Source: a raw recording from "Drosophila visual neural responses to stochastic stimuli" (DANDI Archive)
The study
The authors changed ion channel expression in single cell types of the fly's motion-detection circuit and imaged neurons with two-photon microscopy during visual stimulation. T4 (light edges) and T5 (dark edges) are direction-selective cells; Tm3, with Mi1, excites T4, while Mi4 and CT1 inhibit it.

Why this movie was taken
It is one of many recordings and was not chosen for its content. It shows the optic lobe of a living female fly with RNAi against the potassium channel slowpoke in Tm3. T4 and T5 carry GCaMP6f, brighter when calcium rises (930 nm excitation). Left: fluorescence at one fixed contrast. Right: dF/F against each pixel's 25th percentile in this clip, from -39.4% (black) to +508.5% (white), dim pixels damped. The clip is raw frames 1-780 of 12762, four averaged per frame: 195 frames, about 0.31 s apart, 0 to 59.69 s, assuming the stated 13 Hz (a series header says 3 Hz, taken as an error). It is smoothed by 1 px, enlarged 2x and apparently already motion-corrected, so black margins or jumps may appear. Stripes or uniform flicker are probably stray stimulus light. The stimulus shown, its timing and the scale are not recorded; orientation may be rotated or mirrored.

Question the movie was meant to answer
How does the timing of input neurons such as Tm3 bear on the speed tuning of T4 and T5 responses?

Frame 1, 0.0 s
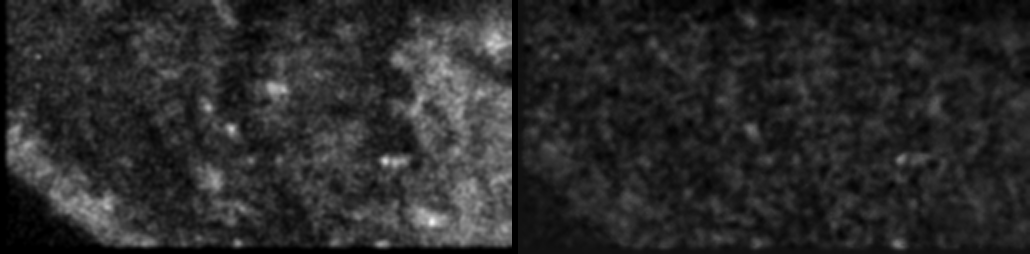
The neurons here are T4 and T5, the first direction-selective cells of the fly's motion pathway, and they are mostly quiet as the clip opens. Each T4 cell compares light signals from neighbouring points in space. Mi1 and Tm3 excite it, Mi4 and CT1 inhibit it, and the relative timing of these inputs makes one direction of motion drive it best, over a limited range of speeds. T5 does the equivalent for dark edges using other inputs. From other work, T4 and T5 axons sort by preferred direction into four lobula plate layers.

RNAi targets slowpoke, a calcium-activated potassium channel that helps repolarise the membrane, in Tm3. Losing it would probably alter how quickly Tm3 responses end, and so shift T4's speed tuning; T5 should be less directly affected.

GCaMP6f is brightest in a broad zone on one side and a band along the opposite edge, with dimmer tissue and a few bright spots between. These are probably neuropil full of T4/T5 processes, but I cannot assign layers from this frame. Raw brightness also reflects expression and process density; dF/F is low nearly everywhere, with only a few small spots slightly raised, so calcium sits near baseline, with no clear visual response yet.

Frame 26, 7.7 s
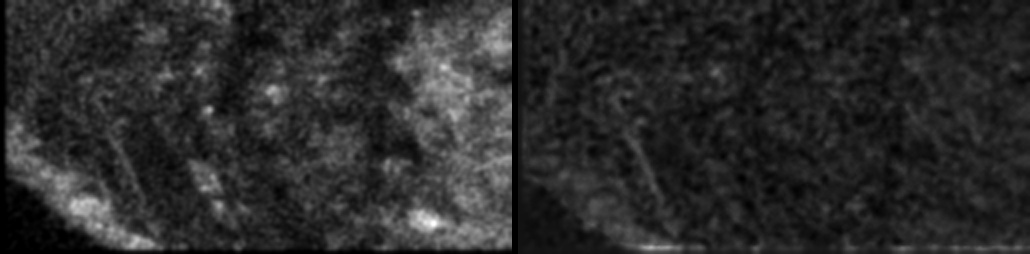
The T4/T5 population opens with a brief, widespread calcium rise, falls quiet, and then starts a new response at the edge band. The dim tissue between the two bright zones gains about a third in fluorescence within 0.6 s, and one compact spot with two or three neighbours brightens most, peaking before 1 s. Nearly all of it has faded by 4 to 5 s. The spots are probably neurites or small terminals cut in cross-section. A rise right at the start probably answers the screen or laser switching on rather than motion, and its slow decline implies input that tails off.

The broad bright zone changes little. From 7.4 s the edge band brightens, and by 7.7 s it has gained about 35% while a thin, straight neurite becomes visible beside it. The broad zone keeps its brightness and structure, with no large sideways jump, so fresh calcium in the band and in a neurite next to it explains this better than a change of focus.

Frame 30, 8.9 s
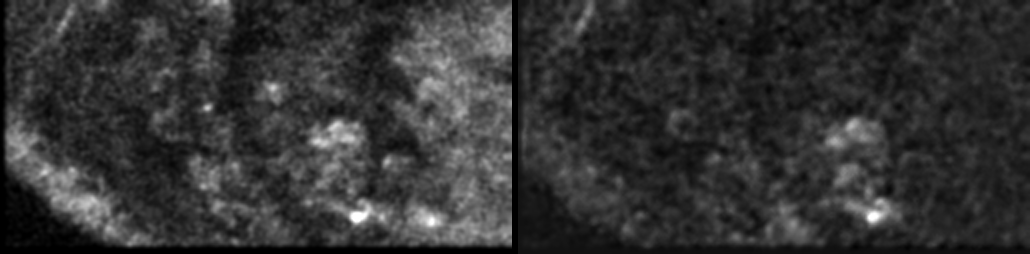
T4/T5 excitation spreads from the edge band into the dim tissue. The band peaks at 8.3 s, about 50% above its level a second earlier, when a small branched patch also lights up in the dim tissue on its side. Beside the broad zone, several patches are at baseline at 8.0 s, faintly raised at 8.3 s, distinct at 8.6 s and brighter still at 8.9 s. The strongest is a compact spot with a short process attached, probably a swelling on a neurite or terminal. Because these patches keep their places while brightening, and the rise builds over more than half a second, sustained excitation of neighbouring cells is the likely cause.

The broad zone rises only about 3% and its structure holds, so this is neither a field-wide response nor an obvious change of focus. The straight neurite beside the band fades and another appears farther along, probably as different neurites are excited. T4 cannot be told from T5 yet, and without stimulus timing the rise says nothing about Tm3.

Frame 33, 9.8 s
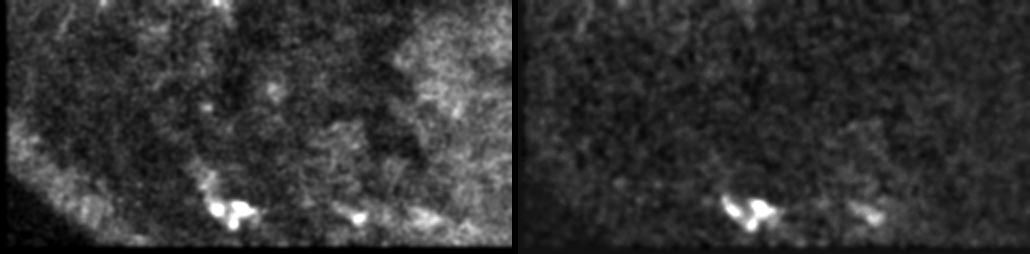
Calcium activity passes from one group of T4/T5 processes to another, which makes a real neural response more convincing. The first group, beside the broad zone, peaks at about 9.2 s, when its compact spot is joined by a row of swellings along a thin process. It then fades, and by 9.8 s only the spot and its short process remain clearly raised. A second cluster, nearer the edge band, appears at 9.2 s and keeps its lobed shape as it brightens through 9.5 and 9.8 s.

The first group's fall within about 0.6 s is compatible with GCaMP6f decay after excitation ends. The faint process between the clusters might link them, but a delay of hundreds of milliseconds is too slow for electrical conduction. Successive excitation of different cells is likelier: T4/T5 are retinotopic, so a moving pattern could do this, as could separate stimuli or cells with different preferred directions. Some focal movement may contribute, but the stable broad zone argues against a field-wide cause.

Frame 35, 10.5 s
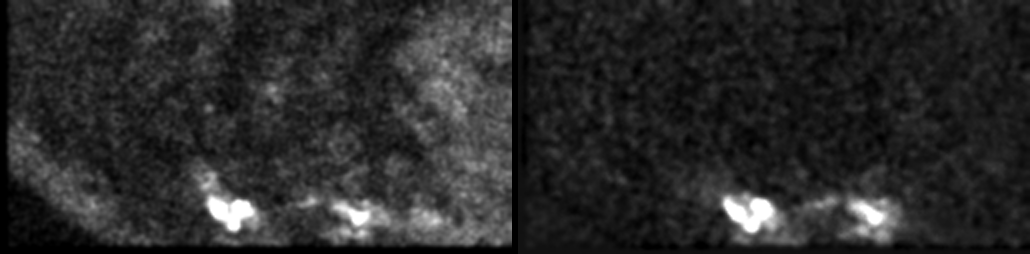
Excitation of T4/T5 processes is now building in both groups at once, so the second group did not simply take over from the first. The lobed cluster nearer the edge band keeps gaining calcium, its lobes swelling and merging by 10.5 s as they reach the top of the display range, which hides any peak. The first group's spot and short process recover from their dip at 9.8 s: they are brighter at 10.2 s, when a second process lights up beside them, and brighter again at 10.5 s.

A renewed rise means fresh calcium entry, probably from another round of synaptic input. This weakens the idea of one moving edge crossing the two groups once; repeated or wider stimulation, or spontaneous activity, fits as well. A thin beaded neurite between them becomes clearer at 10.5 s, but whether it joins them is unresolved.

The broad zone, the edge band and the quiet dim tissue all dim by roughly a fifth to a third between 9.8 and 10.5 s. A change so widespread is probably optical, a slight loss of focus or laser power, although withdrawal of tonic input cannot be excluded. The two groups brighten against it, so their calcium rise is real.

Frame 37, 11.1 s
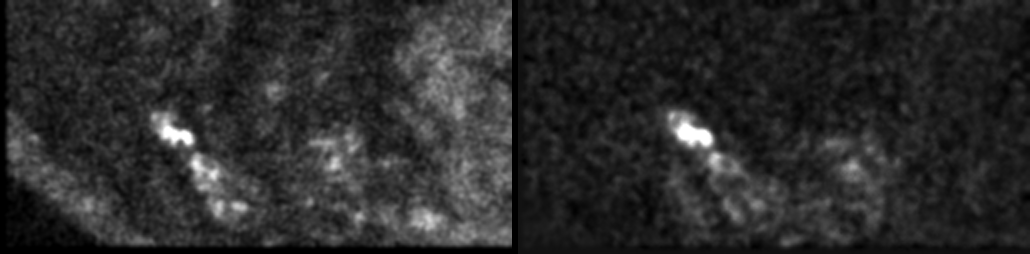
The peak of T4/T5 excitation leaves the lobed cluster and reaches a neighbouring group of processes deeper in the dim tissue. The lobed cluster is already dimming at 10.8 s, when patches just beyond it and a thin curved neurite brighten faintly. By 11.1 s the cluster is mostly down, and a compact group farther along the same line has gone from barely raised to the top of the display range. Beside the broad zone, a weaker shift runs the same way: new patches light up at 10.8 s, and the older spot has faded by 11.1 s.

This shared order, with the broad zone and edge band holding still, fits a pattern sweeping across retinotopic cells, so it partly revives the moving-stimulus idea I had weakened. The cluster's drop within about 0.3 s is near the limit of GCaMP6f decay, so a focal shift may contribute. Ring-shaped profiles with dark centres could be cell bodies, whose nuclei usually exclude GCaMP, or encircling neurites. Nothing here isolates Tm3's effect.

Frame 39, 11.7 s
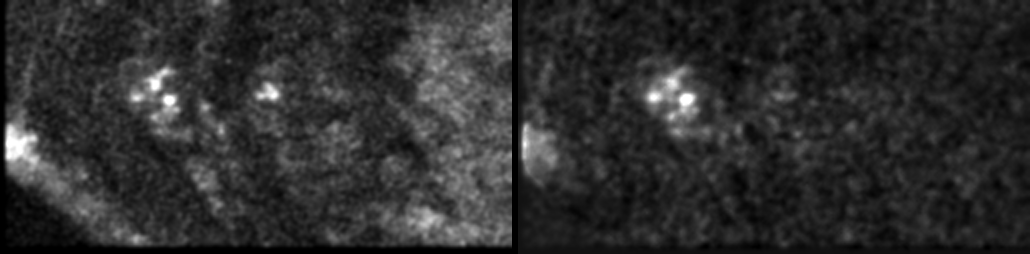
Excitation keeps advancing through the dim tissue, recruiting T4/T5 processes beyond the compact group. At 11.4 s that group is still at the top of the display range, and adjoining processes have brightened. Two small spots just beyond it are only weakly raised. By 11.7 s those two are among the strongest, in the same places, while the group's original two-lobed part is mostly down. Spots brightening in place suggest successive calcium entry rather than one process sliding sideways; they are probably swellings of one arbor or of neighbouring cells. The lobed cluster is back near baseline, and beside the broad zone a weaker row of patches brightens at 11.4 s and is gone by 11.7 s.

The end of the edge band joins in: its fluorescence more than triples between 10.8 and 11.7 s, and a straight neurite running from it becomes visible. A gain that large, confined to one place, is calcium entry rather than a change of focus. A retinotopic sweep fits these parallel events. The two-lobed part loses about two thirds of its rise in 0.3 s, a little faster than the 0.29 s half-decay of purified GCaMP6f at 20 °C (PMC5138832), so slight movement may sharpen that handover.

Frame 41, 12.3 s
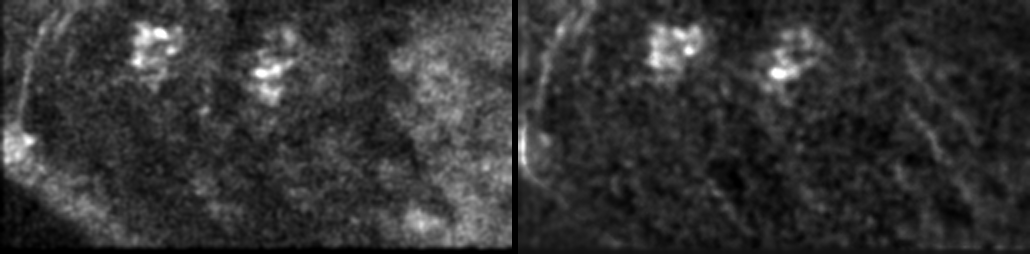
T4/T5 activity now appears in two groups at once, and both advance the same way. The two strong spots of the compact group have faded by 12.0 s, while lobes just beyond them brighten; by 12.3 s a ring-like cluster farther along is brightest. Beside the broad zone, a second cluster rises at 12.0 s and spreads in the same direction by 12.3 s. Both groups advance by about a tenth of the imaged depth in each 0.3 s step. Successive excitation of retinotopic cells along neighbouring paths explains this well, as with one wide moving pattern.

The end of the edge band stays strongly raised, and the straight neurites joined to it and beyond it brighten with it, as if calcium were high in the band's processes and in the axons or cell-body fibres leaving it.

The brain does move at 12.3 s: the broad zone shifts sideways slightly, which produces the thin dF/F lines there. That shift is several times smaller than the groups' advance per step, so sideways movement cannot account for the sweep, though it may blur its details.

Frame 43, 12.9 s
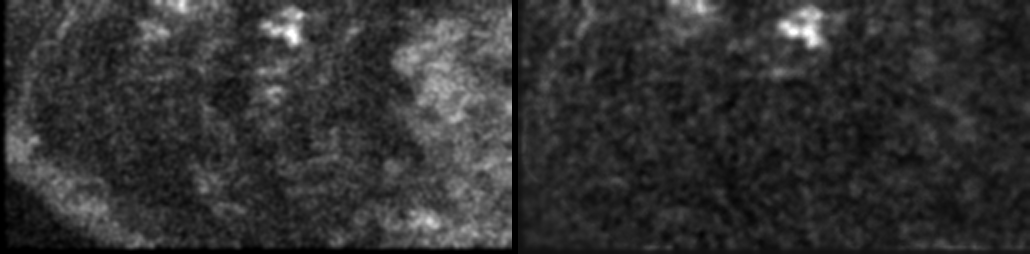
T4/T5 excitation keeps advancing in the same direction in both groups and now reaches the border of the imaged field. In the cluster nearer the broad zone, the spot that led at 12.3 s stays in place and dims stepwise, still distinct at 12.6 s and faint by 12.9 s, while lobes just beyond it reach the top of the display range. In the other group, the ring-like cluster fades as new spots beyond it light up, and by 12.9 s the remaining signal is cut off at the border.

The spot's graded fall suits GCaMP6f decay after input ends, with neighbouring processes recruited next, as retinotopic cells under a moving pattern would be. The end of the edge band and its neurites decay over the same time, and the brain's small sideways shift subsides.

Stray light on the tissue-free corner has more than doubled since 8 s, in step with the sweep. The screen is therefore brightening, most simply because a light edge is crossing it. Light edges drive T4 and dark edges T5 (PMC5582866), so this bout is probably mainly T4 activity.

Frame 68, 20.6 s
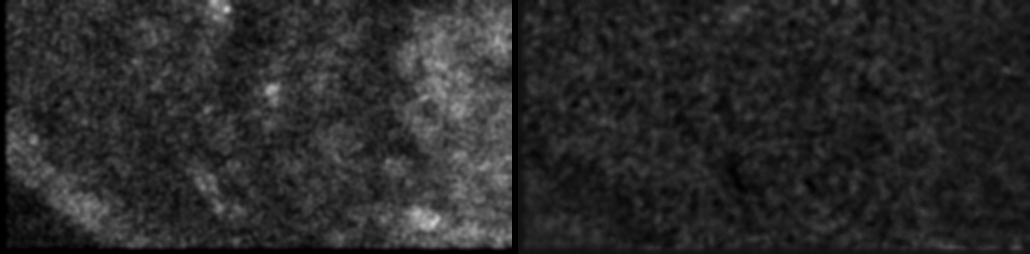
T4/T5 activity in the imaged tissue has ended, and the processes stay near resting calcium for the rest of this interval. The lobes that were at the top of the display range at 12.9 s are almost down by 13.2 s and at baseline by 13.5 s, as GCaMP6f decay allows once excitation stops. No group lights up through 20.6 s. A spot at the field border is faintly raised now and then, probably as it moves in and out of view, and a weak field-wide rise near 18 to 19 s has no local source.

Stray light on the tissue-free corner reaches its highest level by about 14 s and stays there, so the screen has probably become bright and then stood still. T4 and T5 answer motion and scarcely respond to whole-field flashes (PMC13211874), so steady light leaves them at rest. The quiet therefore marks the end of a discrete response to one moving light edge.

The neurites beside the edge band have faded with the rest, as expected if their brightness was calcium. The compact spot still bright in the dim tissue shows no raised dF/F: its brightness is resting fluorescence. No lingering calcium appears, but this does not test Tm3 timing.

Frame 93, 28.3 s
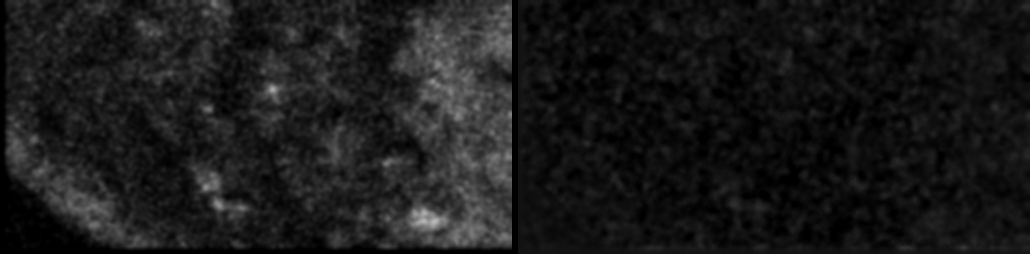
A second bout of T4/T5 excitation begins and ends within this interval, and this time the screen is darkening. At 22.5 s a thin process and two patches near one field border light up. By 22.8 to 23.1 s an elongated, lobed group on the edge-band side is at the top of the display range; it falls over the next 0.6 s. A ring-like group deeper in the dim tissue peaks at 23.7 s, and by 24.0 to 24.6 s weak activity lies farther still. The lobed group flares again at 24.6 s and the ring-like one at about 25 s, before both return to baseline by about 26 s.

The groups brighten and fade in place, so real calcium entry explains them. Activity advances inward from the same border as at 11 s, so the pattern probably moves the same way again.

Stray light on the tissue-free corner falls between about 21 and 26 s, which fits a dark edge crossing the screen. T5 answers dark edges (PMC5582866), so these are probably mainly T5 processes, which do not receive Tm3's input to T4. The edge band gains only 17% here, against about 50% when the screen brightened, so it may contain mainly T4 processes.

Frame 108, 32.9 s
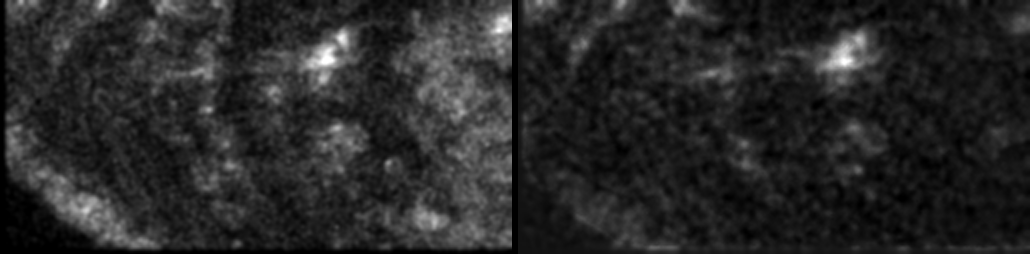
A third bout of T4/T5 excitation begins after about five quiet seconds, and the edge band leads. A patch of the band brightens faintly at 31.4 s, and by 32.0 s the band's fluorescence has more than doubled, along with a few thin neurites and spots beside it. By 32.9 s the band has partly dimmed and activity has spread inward: a lobed group in the dim tissue becomes brightest, with a thin process trailing toward the edge side, and weaker patches rise elsewhere.

The surrounding spots hold their places, so the band's rise is calcium entry. The edge band therefore contains responsive processes and is not a neutral reference. The broad zone's outer corner also begins to brighten by 32.9 s, and a rounded patch brightens where it was already dimly visible.

The band led in the same way from 7.4 s, 24 s earlier, and it answered only weakly in the bout between, when the screen darkened. Stray light is just beginning to rise again, so a second light edge is probably entering. A band that prefers light edges may hold T4 dendrites, which lie in layer 10 of the medulla (PMC6338461), though the layer cannot be identified here.

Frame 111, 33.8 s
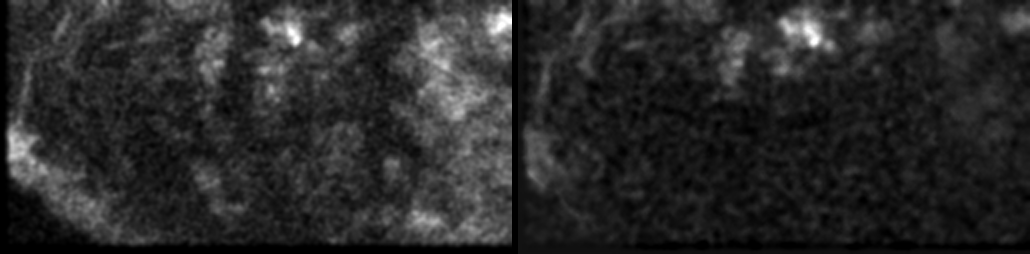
Excitation passes from the lobed T4/T5 group to a neighbouring group on its edge-band side, against one border of the field. The lobed group stays strongly active at 33.2 s, with its two main lobes distinct, then dims in place at 33.5 s and is only faintly raised by 33.8 s. The new group appears beside it at 33.5 s and becomes the brightest by 33.8 s, when further patches rise still nearer the edge side. Because both groups are visible together at 33.5 s, one cluster has not simply slid sideways. Calcium is probably decaying in some processes while fresh synaptic input excites others.

The broad zone now responds too: overall it is about a quarter above its level before the bout, and its outer corner has nearly doubled. This is far more than stray light adds, so the zone is not silent.

This step runs away from the broad zone, so the edge-to-interior order does not describe the whole bout. The end of the edge band more than doubles again, with the neurite joined to it, while the tissue holds still, so calcium rather than a focal shift explains it. Nothing here isolates Tm3's contribution.

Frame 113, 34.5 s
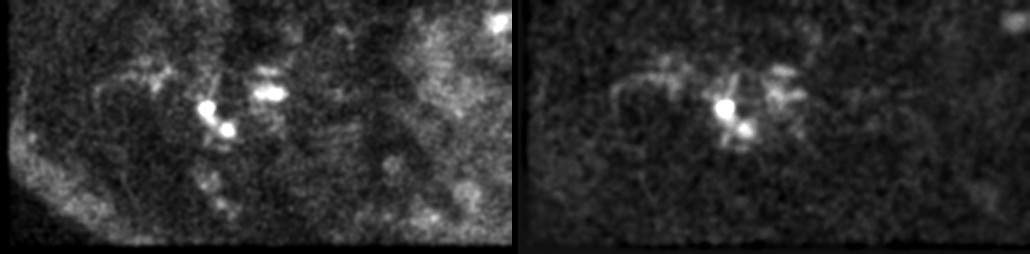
T4/T5 excitation moves again, into the patch on the edge-band side that was only faintly raised at 33.8 s. By 34.2 s that patch is an elongated, strongly active cluster, while the group that led at 33.8 s has mostly dimmed in place. By 34.5 s two compact spots with short processes are brightest, just beyond the cluster. They are probably swellings on neurites or terminals, strongly loaded with calcium. A thin curved neurite still nearer the edge band brightens too and gains swellings along its length, so new cells or arbors are probably being excited in turn, as by a moving pattern.

The broad zone reaches its highest level of the bout, about 30% above rest, and its outer corner is doubled, so more of the population is engaged than the bright spots suggest. The end of the edge band fades as GCaMP6f decay would predict.

The brain jumps sideways slightly at 34.2 s and is back by 34.5 s, so the change from cluster to sharp spots may be partly movement. The neighbouring group contains a spot bright in fluorescence but only moderately raised in dF/F, so much of its brightness is resting signal. Tm3's role remains untested.

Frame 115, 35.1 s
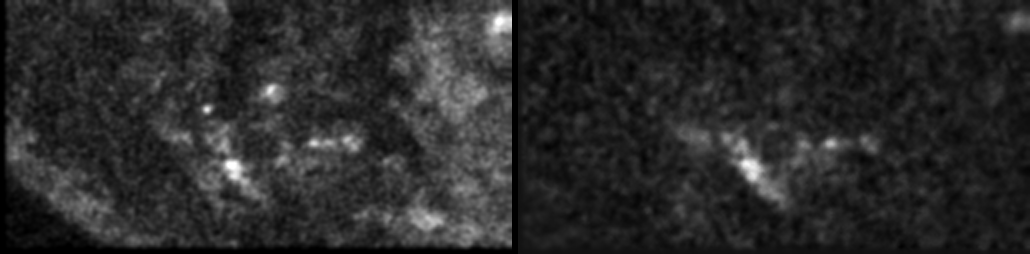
Excitation now advances as a broad front through the dim tissue, turning away from the edgeward course of the previous steps. By 34.8 s the larger of the two strong T4/T5 spots has begun to dim in place, and a cluster of swellings has lit up around and beyond the smaller one. By 35.1 s activity lies farther on, in an elongated process. On the broad-zone side, the neighbouring group gives way to a patch and then a beaded row, probably swellings along a neurite. On the edge side, the curved neurite fades and a faint patch rises.

All three shift the same way while resting landmarks hold still, so the tissue is not sliding sideways. One wide moving pattern exciting successive retinotopic cells would fit. The strongest spot still keeps roughly two fifths of its rise at 35.1 s, a decline that GCaMP6f decay can follow, so drift is not needed to explain it. Stray light on the tissue-free corner has about doubled since the bout began, so the pattern is again probably a light edge and the cells mainly T4. Two compact spots persist in fluorescence with little raised dF/F, showing that much of their remaining brightness is resting signal.

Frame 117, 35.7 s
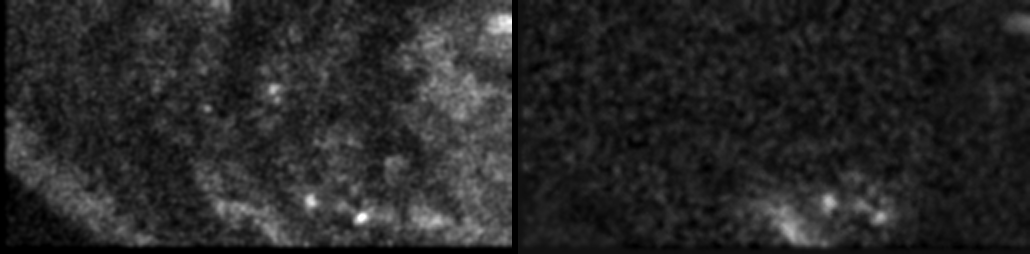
The front of T4/T5 excitation keeps its course and reaches the border of the imaged field, but it is the border opposite the one the first bout reached at 12.9 s. By 35.4 s the elongated signal extends farther in that direction and has left its former brightest part; by 35.7 s it lies against the border, so activity may continue unseen. On the broad-zone side, the beaded row dims in place by 35.4 s as a compact spot lights up beyond it. That spot holds its position at 35.7 s, when a second one appears beside it.

Fading in one place and brightening in another suggests GCaMP6f decay in earlier processes and fresh calcium entry in others, as a moving pattern could cause in retinotopic cells. Since 33.8 s the front has crossed nearly three quarters of the imaged depth in about 1.9 s. The screen brightened in both the first and third bouts, but activity crossed the same tissue in opposite directions, so the light edge probably moved in opposite directions. The outer corner of the broad zone stays raised. Tm3's influence remains unresolved.

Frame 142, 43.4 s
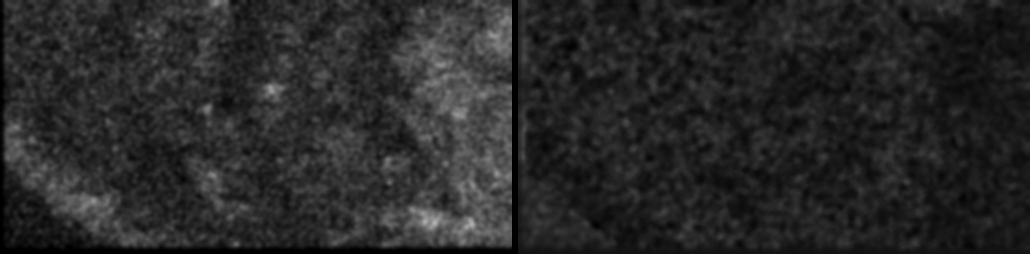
The third bout of T4/T5 excitation has ended, and the population is quiet again. The elongated process at the border and the compact spots toward the broad zone, still active at 35.7 s, are weak at 36.0 s and at baseline by 36.6 s, as GCaMP6f decay allows once calcium entry stops. The outer corner of the broad zone is slower: it is still about a third above rest at 36.6 s and settles only at about 38 to 39 s, so calcium lingers or weak input continues there. No other group rises through 43.4 s.

The edge band, the broad zone and the resting spot in the dim tissue stay in place, so the silence is not a loss of the imaging plane. Stray light stays high throughout, so the screen is probably bright and still, which leaves T4 and T5 undriven.

The first and third bouts each lasted about five to six seconds, both came with a brightening screen, and both were followed by a quiet bright phase, so these are discrete stimulus epochs. Without the stimulus record or a matched control fly, the return to rest does not reveal how Tm3's slowpoke loss affects response duration.

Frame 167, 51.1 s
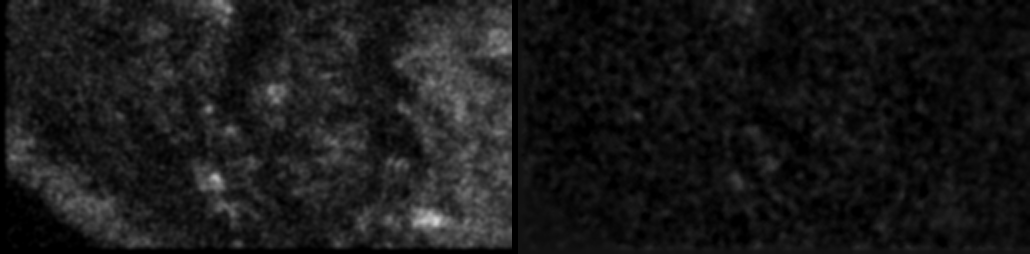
A fourth bout of T4/T5 excitation begins at 45.5 s, after about nine quiet seconds, while the screen darkens. A spot and a lobed group at the field border rise first. Activity then runs inward, through a branched group at 46.5 to 46.8 s and two strong swellings at 47.1 s, to a chain of swellings at 47.4 to 47.7 s that leads toward the opposite border. Swellings dim in place behind the front, as GCaMP6f decay predicts.

This is the direction taken by the third bout's front from 33.8 to 35.7 s, and the reverse of the first two bouts. Stray light falls between about 45 and 51 s, so the pattern is probably a dark edge moving that way, and the cells mainly T5. The edge band gains only about 15%, as it did when the screen last darkened. A patch on the edge-band side brightens at 49.2 to 50.5 s, and faint dF/F lingers nearby to 51.1 s, too long for decay alone, so weak input may continue.

The four bouts so far pair light with dark and one direction with the other: light and dark edges one way, then light and dark edges the other. Tm3's effect remains untested.

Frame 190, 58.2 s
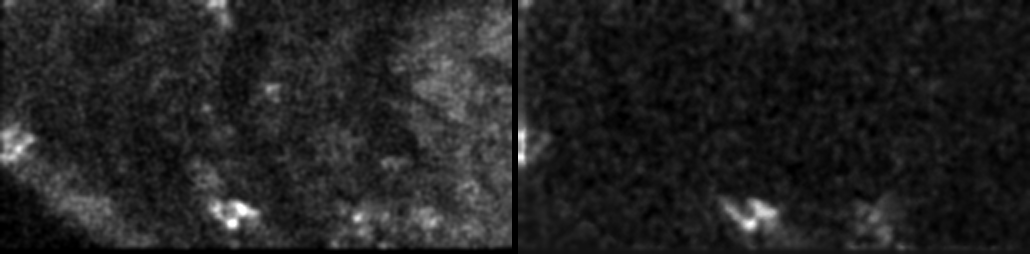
A fifth bout of T4/T5 excitation begins after the fourth fades to baseline by about 52 s. One patch in the dim tissue flickers faintly at 54.8 s. The edge band then leads: it brightens from 55.7 s and about doubles by 56.0 to 56.6 s, when diffuse patches also rise in the dim tissue toward the broad zone. From 57.5 s two groups near one border become active, and by 58.2 s they dominate: a lobed, probably varicose one at the top of the display range and a weaker one toward the broad zone. Decay in some cells and fresh calcium entry in others would explain this.

The band's rise comes 24 s after the third bout's and 48 s after the first's, and it is weak whenever the screen darkens. Stray light begins to climb again at about 57 s, so another light edge is probably entering and the cells are mainly T4. Such regularity makes spontaneous firing very unlikely.

The end of the edge band is raised by 58 s, close to the field's edge but in the same place as before, so this is probably calcium. Tm3's effect remains untested.

